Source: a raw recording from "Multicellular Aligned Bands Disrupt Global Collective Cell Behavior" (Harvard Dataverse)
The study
The authors confine primary pig aortic valve interstitial cells to microcontact-printed circular collagen islands, nominally 400 µm across, on polyacrylamide gels of about 20 kPa, and study the cells' collective organisation and behaviour. Other experiments in the archive image islands daily or deplete calcium; this island is untreated.

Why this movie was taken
It is one of several 24 h time-lapses following single islands; the authors' file name labels this one 'not confluent'. The cell type is inferred from the paper. Grey is phase contrast. Red is the authors' overlay, inferred to be propidium iodide (nuclei of dead cells), applied at the start; its brightness is uncalibrated and changes across the whole experiment, so fading does not show recovery or clearance. There are 50 frames; 30 min per frame (about 24.5 h) and about 1 µm per pixel are inferred, not recorded. Culture age at the start is unknown and no stimulus is recorded. The crop follows the island; any black margins are outside the camera field, and abrupt whole-frame focus or shading changes are artefacts. Grey was divided by each frame's median and shown at fixed contrast.

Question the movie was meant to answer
How do the shape, arrangement, movement and number of cells on a confined island change, if at all, over about a day, and where do red marks lie?

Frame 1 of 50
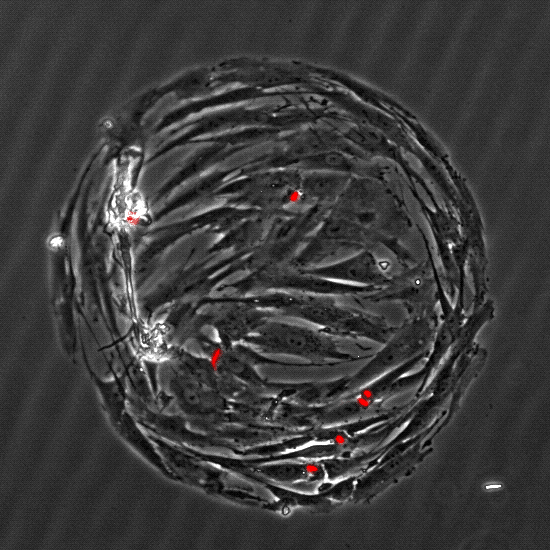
Valve interstitial cells are the fibroblast-like cells that maintain the matrix of the heart valve leaflet. They adhere to collagen through integrins and pull on it with actomyosin, and in culture they can become more contractile, myofibroblast-like cells. Here they are held on a disc of collagen on a gel soft enough to deform under traction. With little to grip beyond the disc, the cells must organise by steering along its boundary and by pulling on and crowding one another. The movie asks whether that organisation, and cell number and survival, change over about a day.

The island is already well organised. Elongated cells at the rim lie along the boundary in a nearly continuous band, while interior cells run across the disc, many fanning out from one flank. There, two phase-bright, thickened clumps are joined by a straight strand. This is probably a cord of cells or matrix under tension, though a still image cannot show force. Broad, flat cells with visible nuclei and pale gaps between neighbours fit the "not confluent" label.

Propidium iodide enters cells whose membranes have failed. It marks a few compact sites, mostly in the lower part of the island, plus patchy signal in the upper clump. Most cells are unmarked and spread, so death is sparse at the start.

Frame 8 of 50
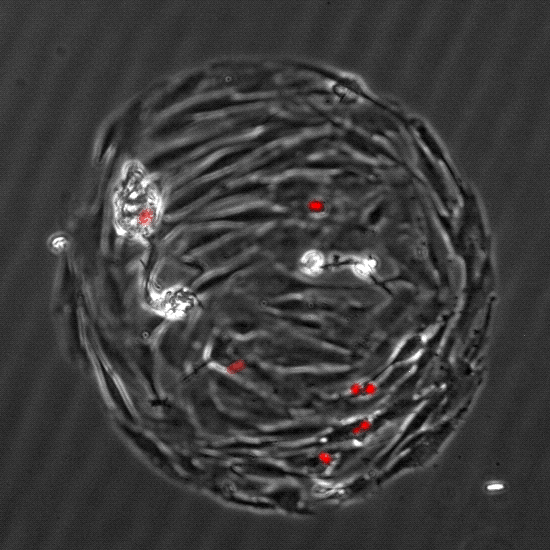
The island is still proliferating. An interior cell that had been a thin spindle rounded up, and one frame later two bright, rounded bodies lie about 50 µm apart, joined by a thin dark process. This is most likely mitosis, with the daughters pulling apart along the local cell axis as they re-adhere. Two earlier roundings, beside the lower clump and near the lower rim, also gave way to elongated, respreading cells and were probably divisions too.

The clumps are mechanically active. The upper one lost its tapered extension toward the rim and became compact. The lower one then jumped toward it by roughly 30 µm in the last frame interval. That recoil supports the earlier guess of tension, probably released when an anchorage failed; the strand is now bent, so it no longer looks taut.

No clear new propidium iodide sites appear. The existing ones shifted by about 15–25 µm while debris outside stayed put, so moving cells probably carry the dead material. Softer focus prevents judging whether gaps closed.

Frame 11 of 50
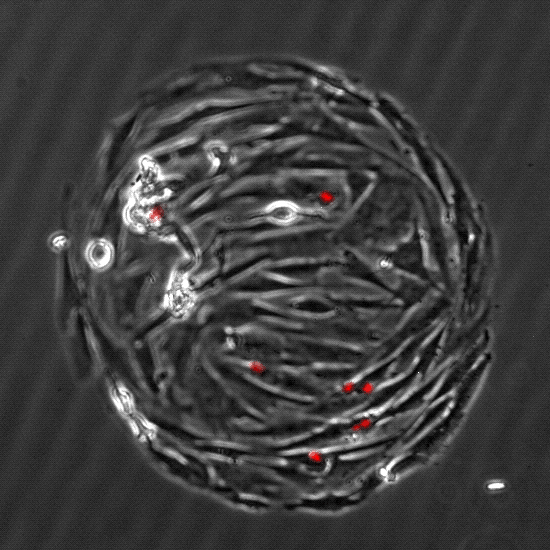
The island is adding cells along its existing alignment. The two rounded interior bodies flattened into elongated cells within about 30–60 min, which strengthens the division reading. At the lower flank of the rim, a cell swelled into a lens shape, and one frame later two bright bodies lie about 40 µm apart along the boundary, probably daughters separating along the band. Two rounded bodies also appeared beside the upper clump; one has since flattened or moved away, and whether they were sisters is unclear. Another cell has now rounded near the rim, and a spindle in the interior bulges while keeping its long processes, probably entering mitosis. None of these cells carries propidium iodide, which argues against membrane-failing death.

The clumps stayed close together, while their strand swung from one bend to the opposite one. It still bears no obvious tension.

No new death sites appeared. Existing sites moved up to about 20 µm in different directions, supporting transport by local cell movement.

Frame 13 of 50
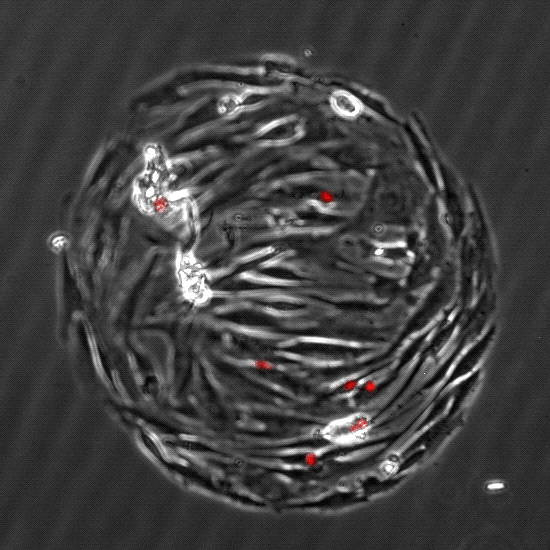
The island has entered a burst of division. Four cells probably split almost together: the bulging spindle, the rounded cell near the rim, a lens-shaped interior cell that rounded up, and another at the flank opposite the clumps. Each formed a bright two-lobed body, then flattened within about 30 min; at the flank, two parallel, elongated cells now lie in its place, probably daughters. The earlier guess that the spindle was entering mitosis is supported. More cells are bulging or rounding near the upper rim, so the burst may continue, though it need not be synchronised.

The lower clump's tether toward the rim splayed while the connecting strand briefly straightened. The tether then disappeared, the strand kinked again and the clump elongated, consistent with lost anchorage.

A large bright body has appeared over an existing propidium iodide site. It could be a cell rounding beside dead material or one detaching; the older mark cannot show that it is dying. No clearly new death sites appear.

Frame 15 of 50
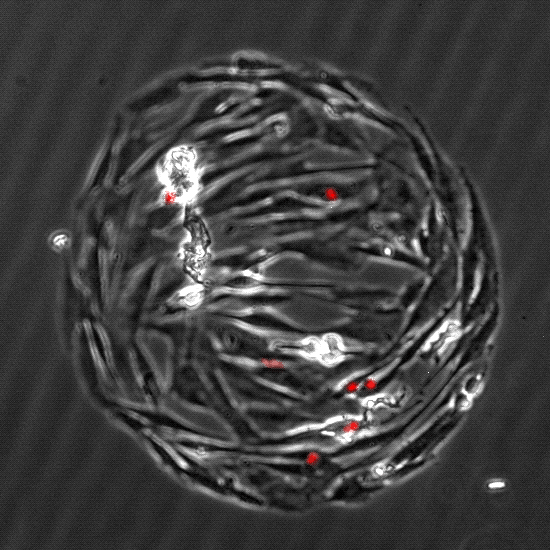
The division burst continues, with up to six more probable divisions. Both cells flagged near the upper rim became two-lobed and then largely flattened. An interior spindle bulged at one end and now forms two touching bright bodies on the same axis. A cell in the lower flank band rounded, then elongated into a paired form along the boundary, and a rim cell near it now shows two small bodies. The large cell over the older propidium iodide site also became two-lobed, then gave way to elongated, ragged processes. This favours a live cell rounding beside dead material, and the same seven death sites remain.

The clumps are being drawn into one column: the upper one shifted inward and the lower moved toward it by about 30 µm, shortening the strand. A bright body separated from the lower clump and stayed behind, perhaps a rounding cell or a torn fragment.

Smooth, lens-shaped spaces have opened between interior cells beside the column. They are probably bare substrate exposed as cells draw into bundles, though very flat cells could look alike. Proliferation is therefore not yet closing the layer.

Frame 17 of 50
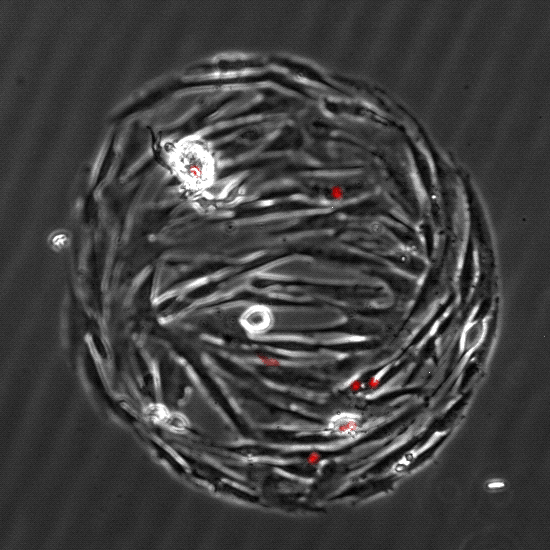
The two clumps have merged into one compact mass, completing the contraction that had been drawing them into a column. The lower clump swung in beside the upper one, moving roughly 55 µm in one frame interval with dark, splayed tethers, and by the next frame the strand was no longer distinguishable. So rapid a move fits release of an anchorage and recoil, probably with pulling by attached cells. The clump's propidium iodide site travelled with it. All seven sites remain, with no clear new deaths; the ragged body over one of them has rounded up again. Where the lower clump had lain, interior cells now converge on a sharp point near the flank.

Divisions continue. A lower-flank cell swelled into a lens and became two touching bodies. A paired bright body appeared in the interior, about 45 µm from where the clump had left a body behind, then gave way to elongated cells. It may be that same body, which would favour a rounding cell over a fragment. Another interior cell has rounded beside a gap, and a rim cell is swelling; both are probably entering mitosis.

Elongated cells now cross or border the interior spaces, which have narrowed but not closed.

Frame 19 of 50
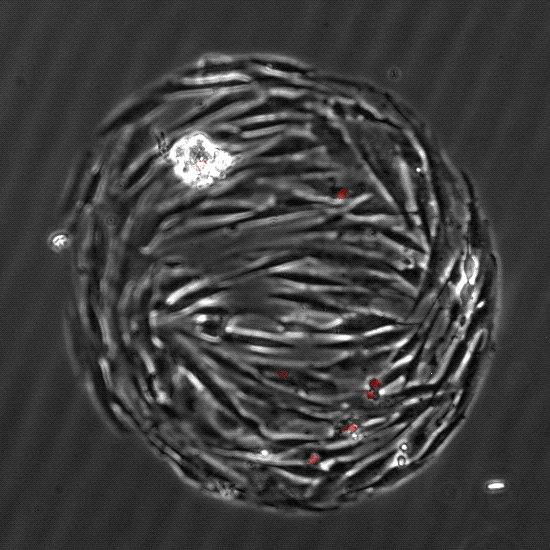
Cells entering division are completing it and starting to fill the interior. Both cells flagged earlier rounded up and split: the interior one became two touching bodies and then flattened, leaving elongated cells within the former gap, while the rim cell's two bodies lay along the boundary before losing their brightness. The lower-flank pair also flattened. These sequences support the mitosis reading. Just along the rim, a lens-shaped cell with a long thin process has brightened and is now pinched into two lobes, so it is probably dividing too.

The interior spaces are now largely crossed by aligned cells, whereas a smooth, triangular area bordered by a straight cell edge has become clearer near the upper flank. Cells are probably redistributing cover as well as adding it.

The merged clump drew in its trailing processes and rounded up, shifting only slightly, as expected once its anchorages are lost.

The same seven propidium iodide sites remain. Two neighbours rotated around each other and drew closer, again suggesting passive transport. The bright body over another site collapsed to small granules, so some of it was probably debris rather than entirely a live cell.

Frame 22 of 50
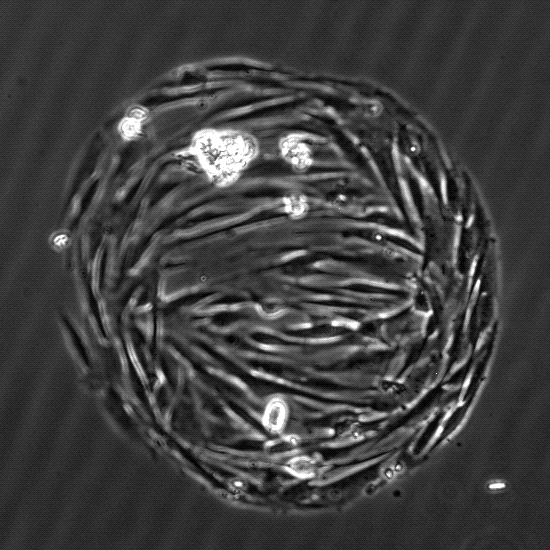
Cells are still dividing, but some of the newly rounded cells may be dying instead. An interior cell rounded into a smooth ball, became irregular and blebbed one frame later, and has now given way to bright, elongated cells on the same axis. This is probably a division, since daughters often bleb as they separate and re-adhere. Two round bodies then appeared beside the merged clump, and both are now lobed. Their fate is open: blebbing during cytokinesis and apoptotic fragmentation look alike here. A rounded oval cell in the lower interior and a bright body at the upper rim are new. The two-lobed rim cell flattened into what look like two adjoining cells, which supports division there.

The clump moved about 25 µm inward and became more lobed, still trailing dark tethers; attached cells probably pull it.

Propidium iodide faded from every site, yet dark, granular remains persist at some of them. Its loss is not clearance, and new deaths can no longer be judged by it. The broad pale interior area also persists, so cover remains incomplete.

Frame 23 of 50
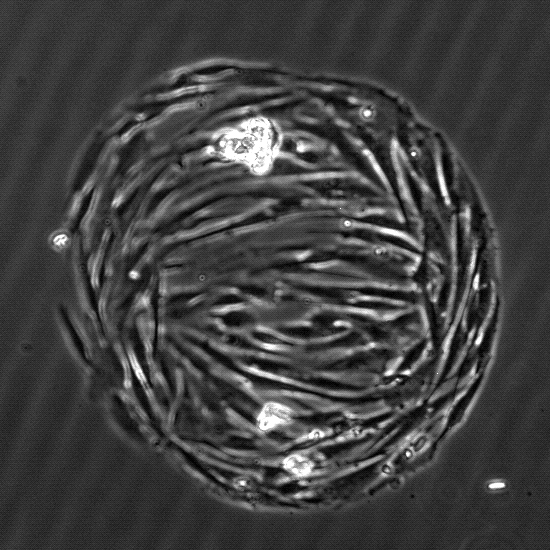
The cells left in doubt last time mostly behaved like dividing cells. The lobed body below the merged clump lost its brightness, leaving elongated cells on the local axis, and the rim body gave way to cells lying along the boundary. Both changes fit daughters respreading better than apoptotic fragmentation, although a loosely attached dead cell could also have floated away. The lobed body beside the clump is harder to read: elongated cells with a small bright remnant lie near its place, but the clump has moved toward it and could have taken in part of it.

In the lower interior, the rounded oval cell has become irregular and ruffled, and a neighbouring lens-shaped cell is now lobed. Both are probably in or just past cytokinesis.

The clump moved about half its own width farther across the island, tapering at its trailing end, probably drawn by attached cells. The broad pale area persists, so these divisions have not yet filled it.

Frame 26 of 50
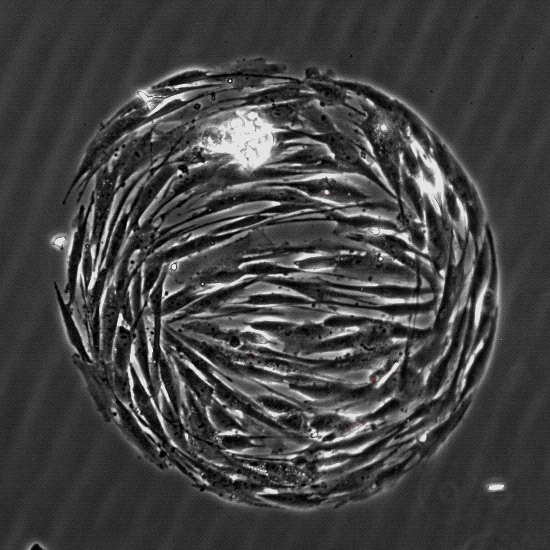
The interior is still proliferating, with daughters respreading along the existing alignment. Both ruffled or lobed cells in the lower interior lost their brightness within one frame, consistent with cytokinesis ending. Just above, another cell rounded into a smooth ball; one frame later it was two touching bright bodies, and elongated cells now lie there. A lens-shaped cell farther inside has brightened along its edges and may round next.

Sharper focus now resolves slender, often overlapping spindles with pale spaces between them. Part of the broad pale area carries faint granular texture, so a very flat cell may cover it; a clear strip remains, so full coverage is still unproven. A long, thin process running along the inner edge of the flank band, across the interior cells, has shifted inward and straightened, perhaps because it is under tension.

The clump became rounder but barely moved, so its migration has paused. Faint propidium iodide is again detectable, chiefly at four of the seven earlier sites and partly beside older granular remains. It came back with the change of focus, so it shows the old dead material persisting, not new deaths.

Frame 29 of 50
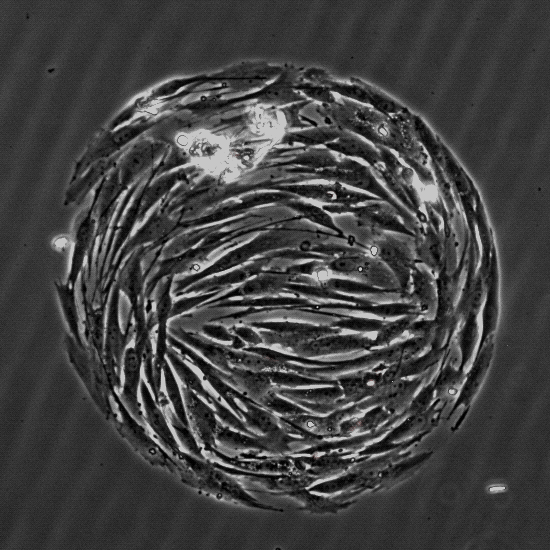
The merged clump is being pulled open. It broadened, then within the last frame interval spread into two bright lobes with aligned strands between them. Attached cells are probably pulling in opposing directions, so the merger was not a stable compaction. The long process across the interior shortened and then largely vanished, consistent with retraction or rupture, though neither proves it was under tension.

Division probably continues at the flank: a cell rounded, became an elongated, lobed bright body along the band, then lost much of its brightness. The lens-shaped interior cell flagged earlier did round up, but it shrank to a smaller bright ball without a clear pair. It could be one slow-spreading daughter or a dying cell, and the faded propidium iodide cannot decide.

Cells have shifted around the pale area, leaving cover patchy. At the lower flank, a notch has deepened between tapered rim cells, suggesting they are drawing back locally from the boundary.

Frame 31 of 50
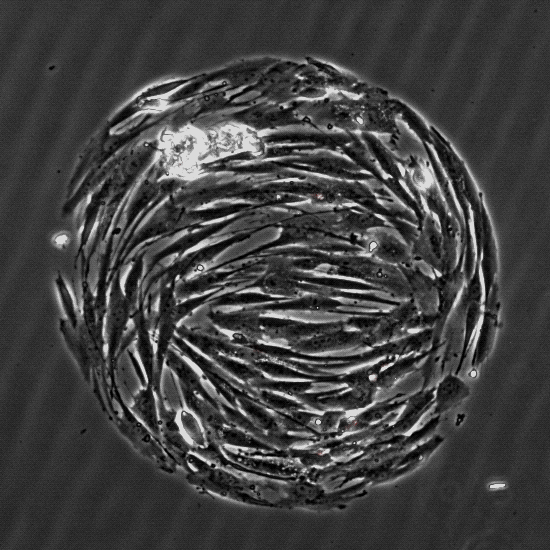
The clump is holding together rather than tearing apart, so my reading that it was being pulled open now looks wrong. Its lobes were briefly joined only by dark strands, then closed up again along the local cell axis as the smaller lobe swung about 30 µm. The strands probably held and contracted, though pulling by attached cells would look similar. A round body lay about 50 µm from its earlier place on the clump for one frame and is now gone from there, while a rounded lobe sits at the clump's edge once more. It may have been a tethered cell that returned, or a loose one that detached.

At the lower flank, retraction is better supported: the tapered rim cell withdrew and left a dark fragment beyond the boundary, and a broad, flat cell now partly fills the notch. Smooth gaps have opened elsewhere, including one just inside the upper rim, so cover is still being redistributed.

The shrunken interior ball vanished without a clear pair, leaving respreading or detachment possible. A lens-shaped lower-flank cell has gained bright edges and may be rounding. Faint propidium iodide marks a small bright body in the upper interior, at the death site already known there, so it is most likely old material.

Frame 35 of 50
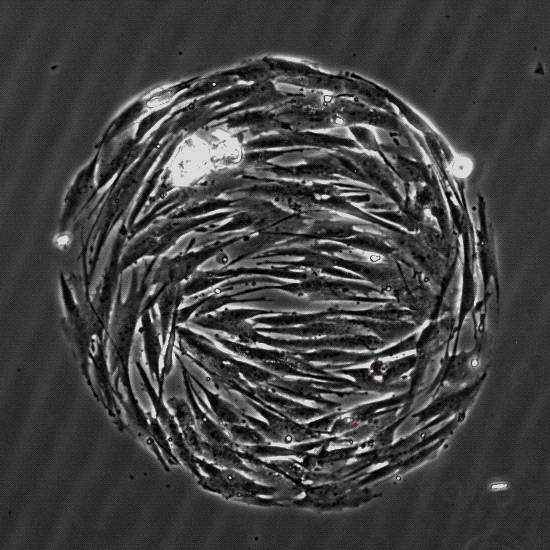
The lower-flank cells are still dividing and fitting their daughters into the local alignment. The lens-shaped cell flagged last time became two touching round bodies along its own axis within one frame interval, then dimmed and elongated. A neighbour rounded next, and one frame later two bright bodies lay about 45 µm apart along the flank, joined by a thin bridge; now only slender, elongated cells remain there. Both sequences are clear divisions.

At the lower-flank notch, rim cells have restored the boundary. The broad cell appears to have given way to, or become, elongated cells along the edge, so the earlier retraction was local and reversible. Interior cells have partly crossed the older gaps near the upper rim and centre, while a long space has opened lower down: cover is still being shuffled.

The clump shortened and tilted, supporting contraction rather than tearing. A smooth, round cell has appeared on the upper rim, either entering mitosis or losing adhesion. Faint, intermittent propidium iodide gives no clear evidence of new death.

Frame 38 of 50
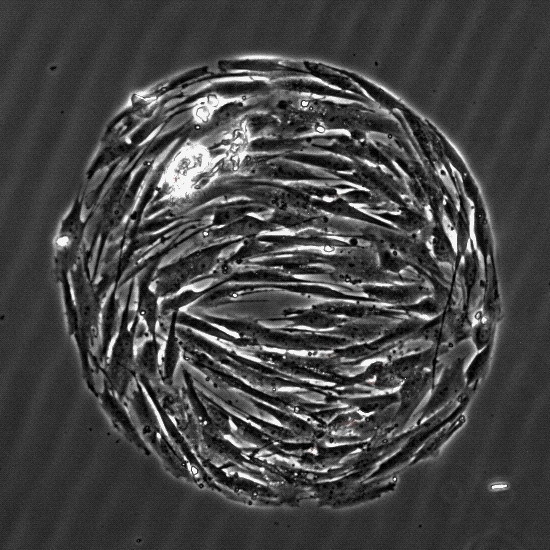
The interior is still dividing. In the upper interior, two adjoining bright bodies appeared and flattened within about an hour, probably a division. Just above the clump, a rounded cell became a pair of touching bodies, probably daughters now separating. The smooth upper-rim cell became irregular, then lost its brightness. Elongated cells now line that edge, but no pair was seen, so respreading and detachment both remain possible.

The clump first pulled its smaller lobe in, then within one frame interval reopened: a thin, crumpled portion lies beside the compact part, still joined by strands. So its contraction was not lasting. Cells may be spreading out of it, or attached neighbours may be stretching loosely held material.

The long central space has widened into a lens, bordered by cells converging at one end and crossed by only a fine process. Cells are probably bundling along the shared axis faster than daughters fill between them. Faint propidium iodide in the clump does not show new death.

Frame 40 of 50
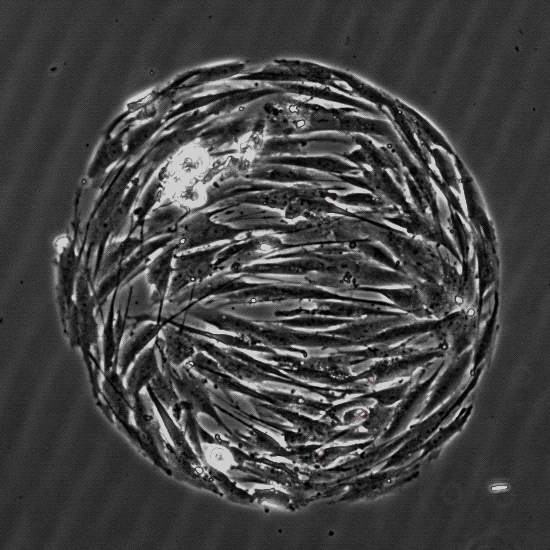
Daughter cells are joining the layer while further cells round up. The two bodies above the clump lost their brightness within one frame interval, leaving elongated cells along the local axis, which supports division there. In the lower flank, a cell has just become a large, smooth, bright ball where only spread cells lay one frame earlier. It is probably entering mitosis, but detachment remains possible. A rounded lobe at the clump's lower end could be a rounding cell or part of the clump.

The clump has stayed open for an hour. Strands still join its crumpled and compact parts, so the reopening was not a brief recoil.

Cells have narrowed the central lens to a slit, so the earlier bundling was not outpacing cover there for long. Meanwhile a pale, smooth space has opened nearer the flank below the clump, crossed by thin processes, again suggesting redistribution. A long process near the opposite flank disappeared, probably by retraction.

Around one older propidium iodide site, a bright-edged oval has formed. A cell may be curling around the remains, though engulfment is unproven.

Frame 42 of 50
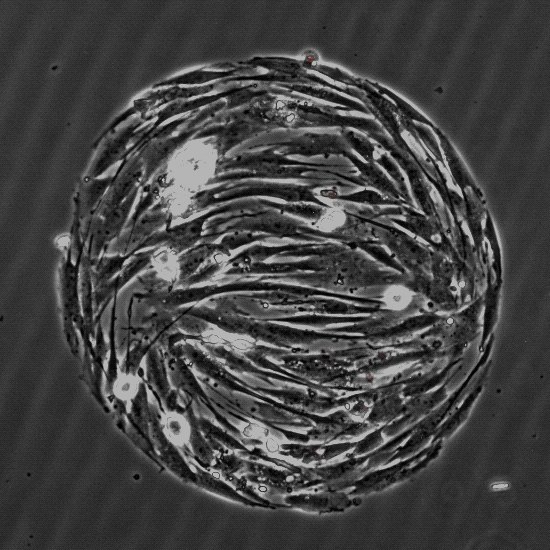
The island has entered another burst of division. The lower-flank ball became two touching bodies within one frame interval, then lost its brightness, favouring mitosis over the detachment I had left open. Two spread cells near the flank below the clump also rounded up. One is now two-lobed, and the other has become two elongated bodies about 30 µm apart along the local axis, probably daughters respreading. Another paired body has appeared in the lower interior. Three further cells, two along the lower flank and one near the opposite end of the interior, are now smooth balls and probably entering mitosis. In the upper interior, a cell beside an older death site has thickened into a bright oval; its fate is open. As cells withdraw to round up, they help keep the flank space open while cell number rises.

The clump drew in its crumpled part within one frame interval, so it repeatedly opens and closes rather than steadily spreading.

The oval around another, lower death site broke into small bodies, weakening the engulfment idea. A propidium iodide-marked body now sits on the upper rim, where none was visible before. It could be a newly expelled dead cell or drifting debris.

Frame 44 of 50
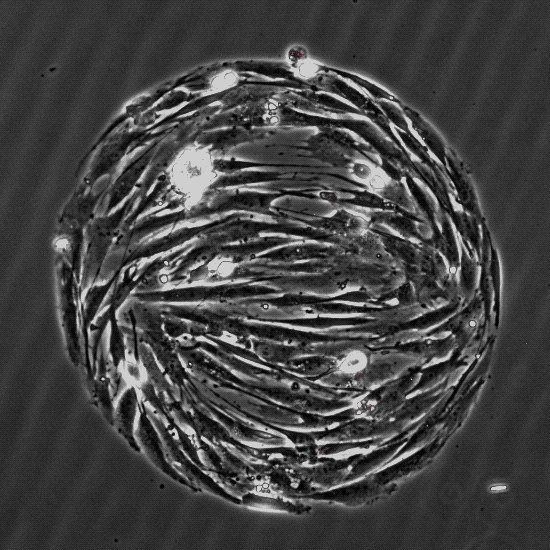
The burst of division has continued, and all three cells flagged as balls went on to divide. Each became two touching or separating bodies within one frame interval. The pair near the far end of the interior and one lower-flank pair have since flattened into elongated cells, while the other flank cell is still respreading. New cells followed: one on the upper rim and one in the upper interior rounded, then became paired along their local axes. The bright oval cell in the upper interior instead shrank and dimmed without a pair. Another cell has rounded in the lower interior, and one beside the propidium iodide-marked rim body is still bright, its fate open.

Elongated cells have drawn together across the flank space, largely closing it as the long diagonal process vanished. Yet smooth gaps have widened or opened in the upper interior, so rounding and bundling still expose area as daughters fill it elsewhere.

The clump stayed compact and drew in its lower fringe. The marked rim body has stayed at the edge for an hour, shifting about 12 µm along it; in the second half of that hour the bright cell beside it moved the same way. Freely drifting debris is therefore less likely: it may be a dead cell held by, and carried with, the rim cells.

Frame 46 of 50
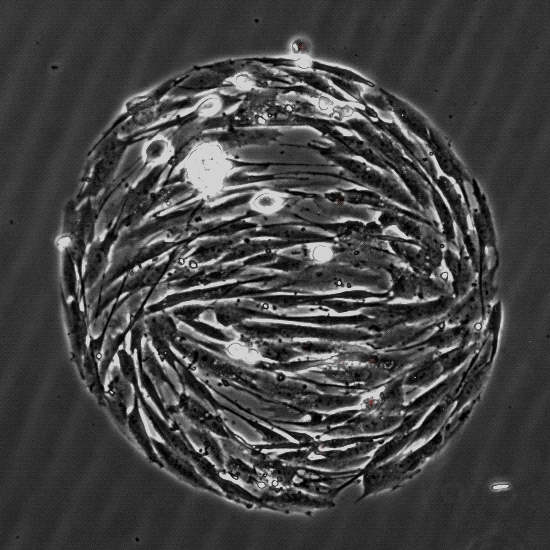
The division burst is carrying on, with each wave of cells recruited from spread cells. The lower-interior ball split into two small bodies that flattened within an hour, and the upper-interior pair lost its brightness. Two more cells, one inside the upper rim and one in the lower interior, rounded and became paired bodies along the local axis. Four others have now rounded around and below the clump; at least three replace lens-shaped cells seen one frame earlier, so swelling into a lens is probably an early step of mitotic rounding here.

Cells have largely covered the small upper-interior gap, but the larger one persists, crossed by thin processes. At the lower rim, cells parted and a notch widened within an hour, probably by local retraction.

The clump extended a tail, then drew it in. Beside the propidium iodide-marked rim body, the bright cell has shrunk without a visible pair, making division less convincing; it may be dying or losing adhesion. The older lower death site that had broken into small bodies roughly doubled its faint signal while most other old sites did not, so something changed locally: dead material exposed or gathered, or a cell dying beside it.

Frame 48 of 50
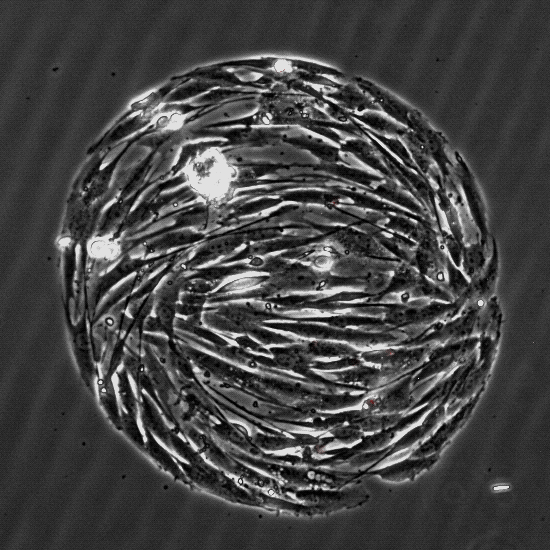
Cell division continues, and alignment near one flank has been rebuilt within one frame interval. Below the clump, the rounded cell split into two joined bodies about 25 µm apart, then lost its brightness among aligned spindles. Above it, another rounded cell shifted and now forms a pair, as does a newly rounded flank cell. The ball beside the clump vanished without a visible pair, so respreading or detachment is possible. The lowest ball shrank and dimmed, its fate unclear.

Near the flank, interior cells that converged on a point now end farther inward, with cells arching around their ends. Spindle-shaped cells confined to discs elsewhere form such orientation defects because interior alignment must meet the curved boundary (PMC8767198); local pulling or division may have moved this one.

The lower notch persists with smoother edges. The propidium iodide-marked rim body left the outer edge; faint signal now touches the adjacent bright cell, so transfer, loss or death of that cell cannot be separated.

